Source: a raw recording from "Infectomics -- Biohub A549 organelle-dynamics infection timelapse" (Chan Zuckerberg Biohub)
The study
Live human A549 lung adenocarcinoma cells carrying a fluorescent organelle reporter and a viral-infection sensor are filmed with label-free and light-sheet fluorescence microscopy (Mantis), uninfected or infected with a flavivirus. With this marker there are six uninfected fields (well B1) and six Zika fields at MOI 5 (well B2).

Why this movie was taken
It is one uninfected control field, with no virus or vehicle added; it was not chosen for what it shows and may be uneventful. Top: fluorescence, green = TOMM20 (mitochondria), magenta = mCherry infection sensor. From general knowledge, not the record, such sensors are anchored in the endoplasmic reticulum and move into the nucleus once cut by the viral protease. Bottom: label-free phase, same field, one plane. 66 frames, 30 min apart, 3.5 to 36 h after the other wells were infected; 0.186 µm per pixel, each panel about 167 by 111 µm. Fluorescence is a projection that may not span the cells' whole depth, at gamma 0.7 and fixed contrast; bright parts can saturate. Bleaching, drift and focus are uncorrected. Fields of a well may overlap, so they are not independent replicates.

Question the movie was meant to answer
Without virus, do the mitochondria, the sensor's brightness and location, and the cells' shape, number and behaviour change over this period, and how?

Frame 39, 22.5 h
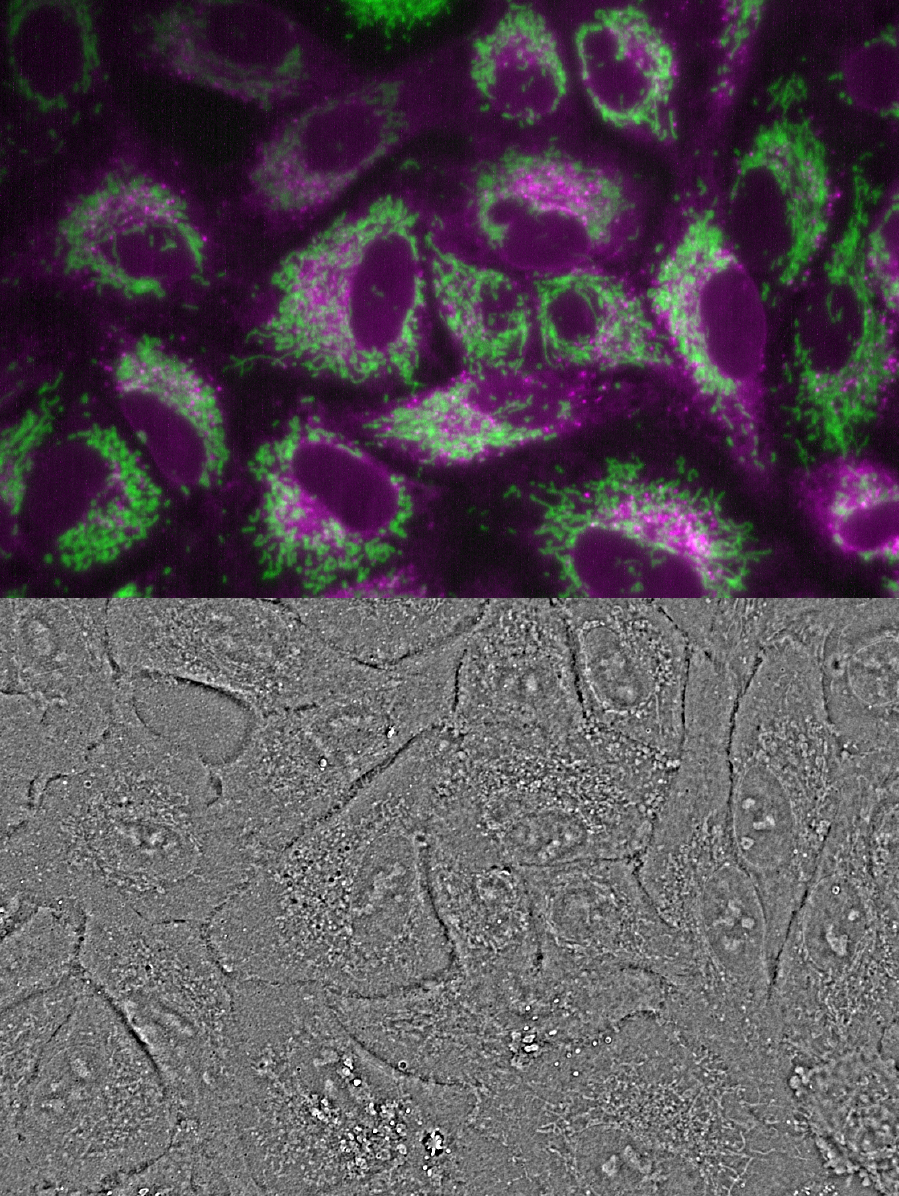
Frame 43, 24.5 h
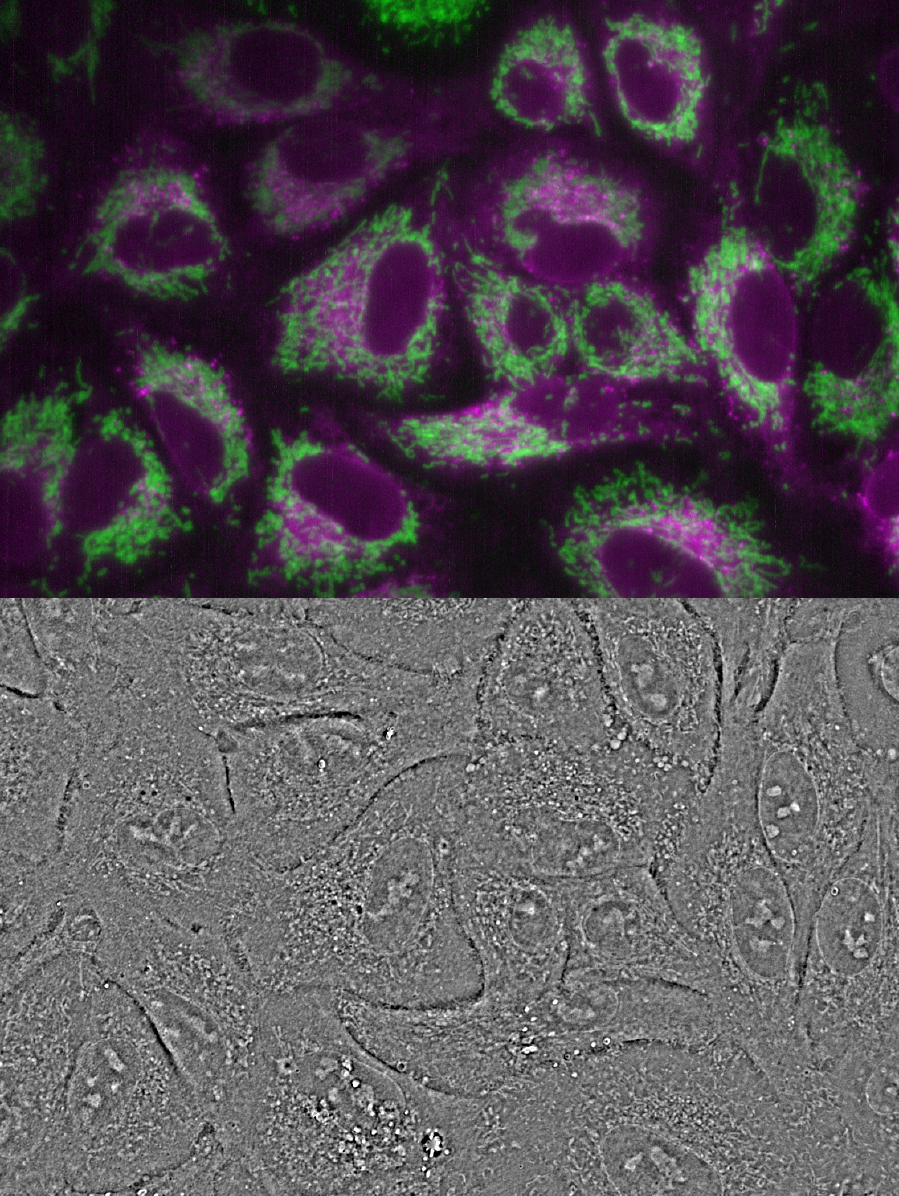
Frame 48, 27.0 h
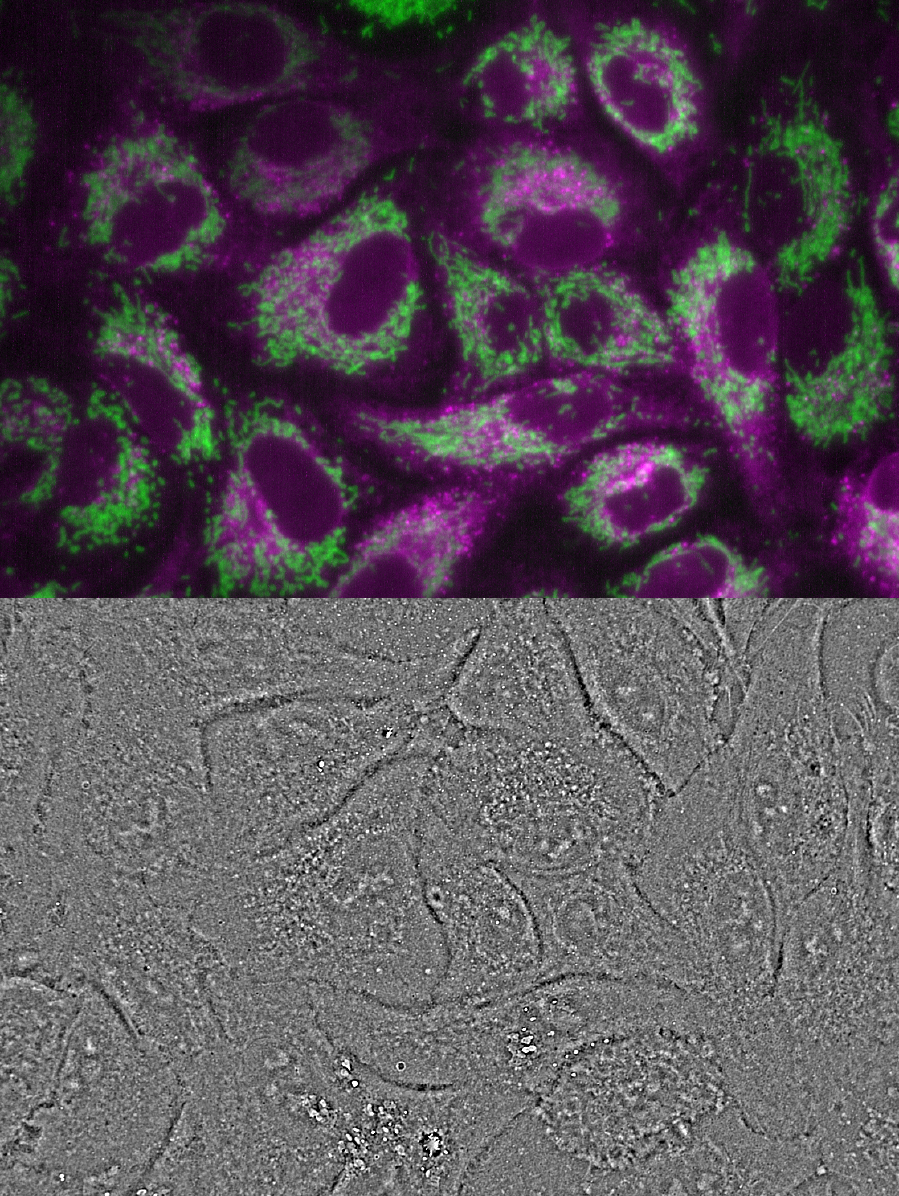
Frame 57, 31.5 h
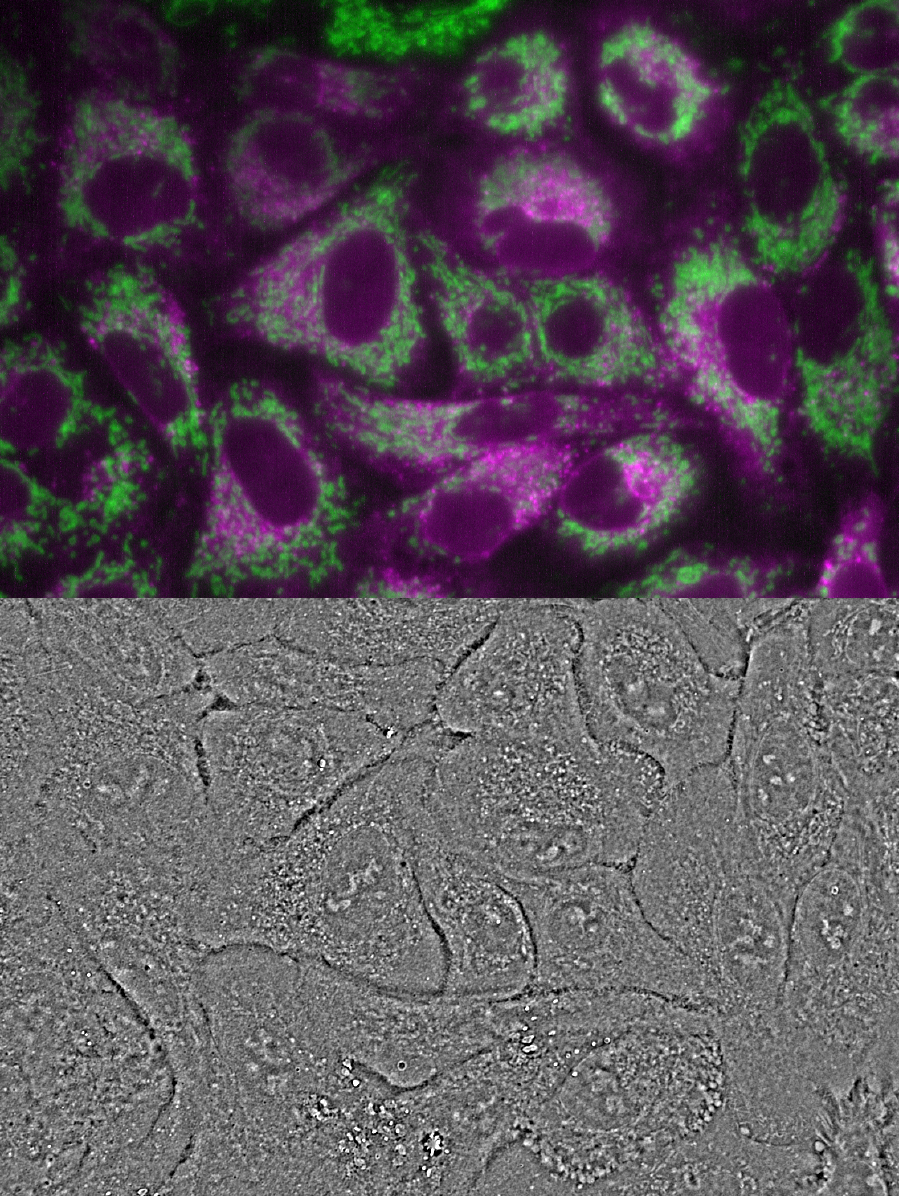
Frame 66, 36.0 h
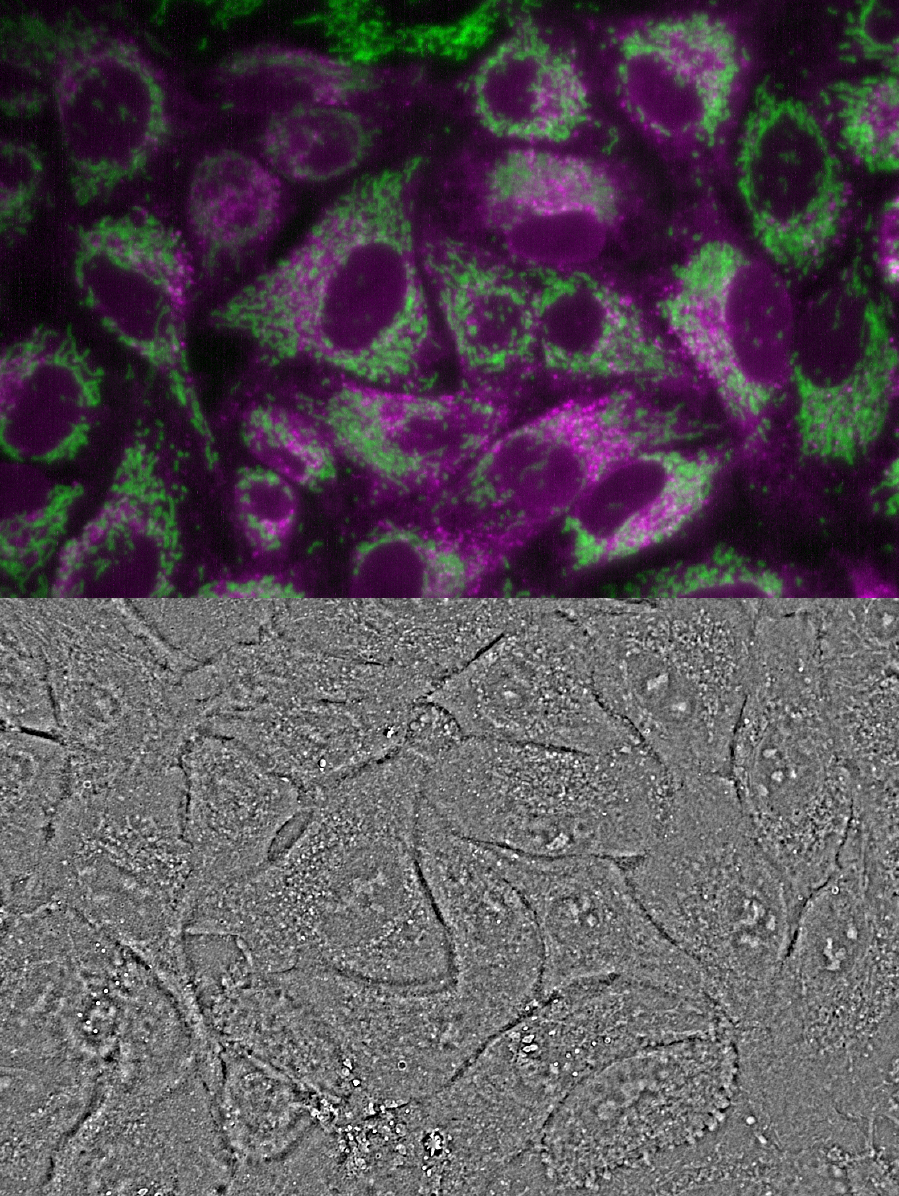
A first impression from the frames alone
Organelle cluster travels around the nucleus while the mitochondrial ring becomes a one-sided cap. Sensor puncta indent the nucleus from above at 27.0 h, reach its upper right to right side at 31.0-32.0 h and its lower right by 33.0-34.0 h. Mitochondria, a nearly closed ring at 27.5-30.0 h, collect on the same side as the cluster until the opposite nuclear face is almost bare at 34.0-36.0 h. The ring-to-cap change with the moving cluster is not described in the notes. It suggests that a cell axis is set after mitosis by a moving centrosome or rotating nucleus that pulls both organelle sets. A turning neighbour-driven cell shape is an alternative.

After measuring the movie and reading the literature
A cell's nucleus turns with its organelle cluster
In one newly divided, uninfected lung cell the nucleus turned by roughly 135 to 195 degrees inside a cell whose outline stayed put, and the organelle cluster beside it turned too, while the mitochondria ended up on one side; most other nuclei measured hardly turned.

What is missing comes first. A cause would need centrosome and lysosome markers, a motor block, depth data and shorter intervals; none exists here. Whole-cell rotation is excluded only by eye, because the automated margin test failed. The wider idea, that such turning sets the axis of new daughters, is not supported: it was seen in the focal daughter, while one other apparently newborn cell, judged by eye, turned only 25 degrees with no matching cluster motion.

What is seen is a single cell. After division at 25.5-26 h, the upper daughter's sensor cluster moved from the upper left of the nucleus to its lower right, about 160 degrees clockwise. The nuclear axis turned about 195 degrees. Texture inside the nucleus, mainly nucleoli, turned 180 degrees in one test and 135 in a coarser one, each clearly above mirror-image controls. Outline landmarks stayed in place. So the nucleus itself probably turned, rather than the cluster orbiting a still nucleus.

Other cells set the limits. Of 22 other windows that passed the test in five uninfected movies of one well, 19 turned 30 degrees or less. Three turned 60 or more: -120 with cluster -141, -75 with cluster -80, and -60 with cluster only -19. In 8 of 22 the automatic cluster angle changed by 45 degrees or more although the nucleus turned 30 or less. That measure is noisy, but it speaks against a general lock. Large turns are therefore uncommon, and the coupling is not general. Fields may overlap, so these are not independent samples.

The mitochondrial ring became one-sided: signal opposite the cluster fell from 0.7-1.6 to 0.18-0.63 of that on its side. It was briefly 0.56 at 27 h, and a coverage measure showed no clean change. Mitochondria led the cluster by up to 100 degrees, so they were not simply drawn to it. The nucleus meanwhile shifted about 11 um to the cell edge; lack of space there is the simpler explanation, by inference.

Projection could distort the dent and the cap, and a nucleus rolling in depth could mimic part of the turn. The nucleoli come from a separate single-plane phase image, which makes this unlikely as the full cause. The cell was picked because it looked striking, so it says nothing of frequency.

The nearest paper I opened describes the compact early-G1 Golgi-centrosome cluster. Nuclear rotation is the title subject of a paper I could not open. What is left is one well-measured example of a known behaviour.

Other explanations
1. Cluster orbits a still nucleus and moulds its dent. Explains contour and cluster, not the nucleolar texture turning 135-180 deg above mirror controls. About 12%.
2. Whole-cell rotation. Outline landmarks hold position by eye, but no automated margin test worked. About 5%.
3. Cap pulled by the moving cluster. For: final alignment. Against: mitochondria lead the cluster by up to 100 deg, and the cap appears as the nucleus meets the edge. About 20%.
4. Neighbour or cell shape pushes the nucleus. For: leftward shift and neighbour contact. Against as the trigger: much of the turn precedes clear contact at 31.5-32 h. About 30%, compatible with the best explanation.
5. Projection, focus or drift, including a nucleus rolling in depth. Could change contour and cluster overlap; less able to turn the single-plane nucleoli coherently. About 3%.

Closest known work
Nearest that I opened: PMC7290758 (Golgi and centrosome through the cell cycle, RPE1; passages read). Same: a compact juxtanuclear organelle cluster in early G1. Differs: Golgi/centrosome markers; the passages read do not report nucleus and cluster turning together. Left as new: one A549 daughter in which nucleus and cluster turn together.
Nearest in subject, not opened: Levy and Holzbaur 2008, 'Dynein drives nuclear rotation during forward progression of motile fibroblasts' (PMC2819424). Title verified in the references of PMC8015250 (opened for passages); the paper is not in the open collection. Same: nuclear rotation in cultured cells. Whether it covers organelles is unread.
PMC2850381 (BICD2, dynein and nuclear pores in G2; passages matching 'rotat' only): those concern image rotation controls, not nuclear rotation.
PMC10317153 (nesprin-1 review; searched for 'rotat'): no match.
Actomyosin-driven nuclear rotation is recalled from memory, not opened.

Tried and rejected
Axis-based tracking of nuclei: 37 tracks, 23 usable; it had no usable window for the cell of interest, so its distribution (median 34 deg, maximum 81 deg within 7 h) is not a base rate. The texture test replaced it; 15 of its 37 tracks failed the limits I set (85% of steps above 0.5, and 0.12 above mirror). One failing track is an automated track of the focal cell itself (-85 deg, 7 of 14 steps).
Field_B_1_000001, frames 35-40: texture steps give about +72 to +92 deg while the axis-tracker's cluster moved -34 deg. Over frames 28-40 the later test gives only +25 deg against cluster -102 deg. Both oppose a lock, but the size of that turn is unsure.
Cell-margin registration: correlation about 0.2, its -168 deg sum is noise. Debris drift estimate: erratic, replaced by viewing.
Literature searches were keyword-limited; one guessed id was unrelated, and three ids were unavailable.
Cannot be run here: centrosome or lysosome marker, dynein inhibition, 3D stack, shorter interval.

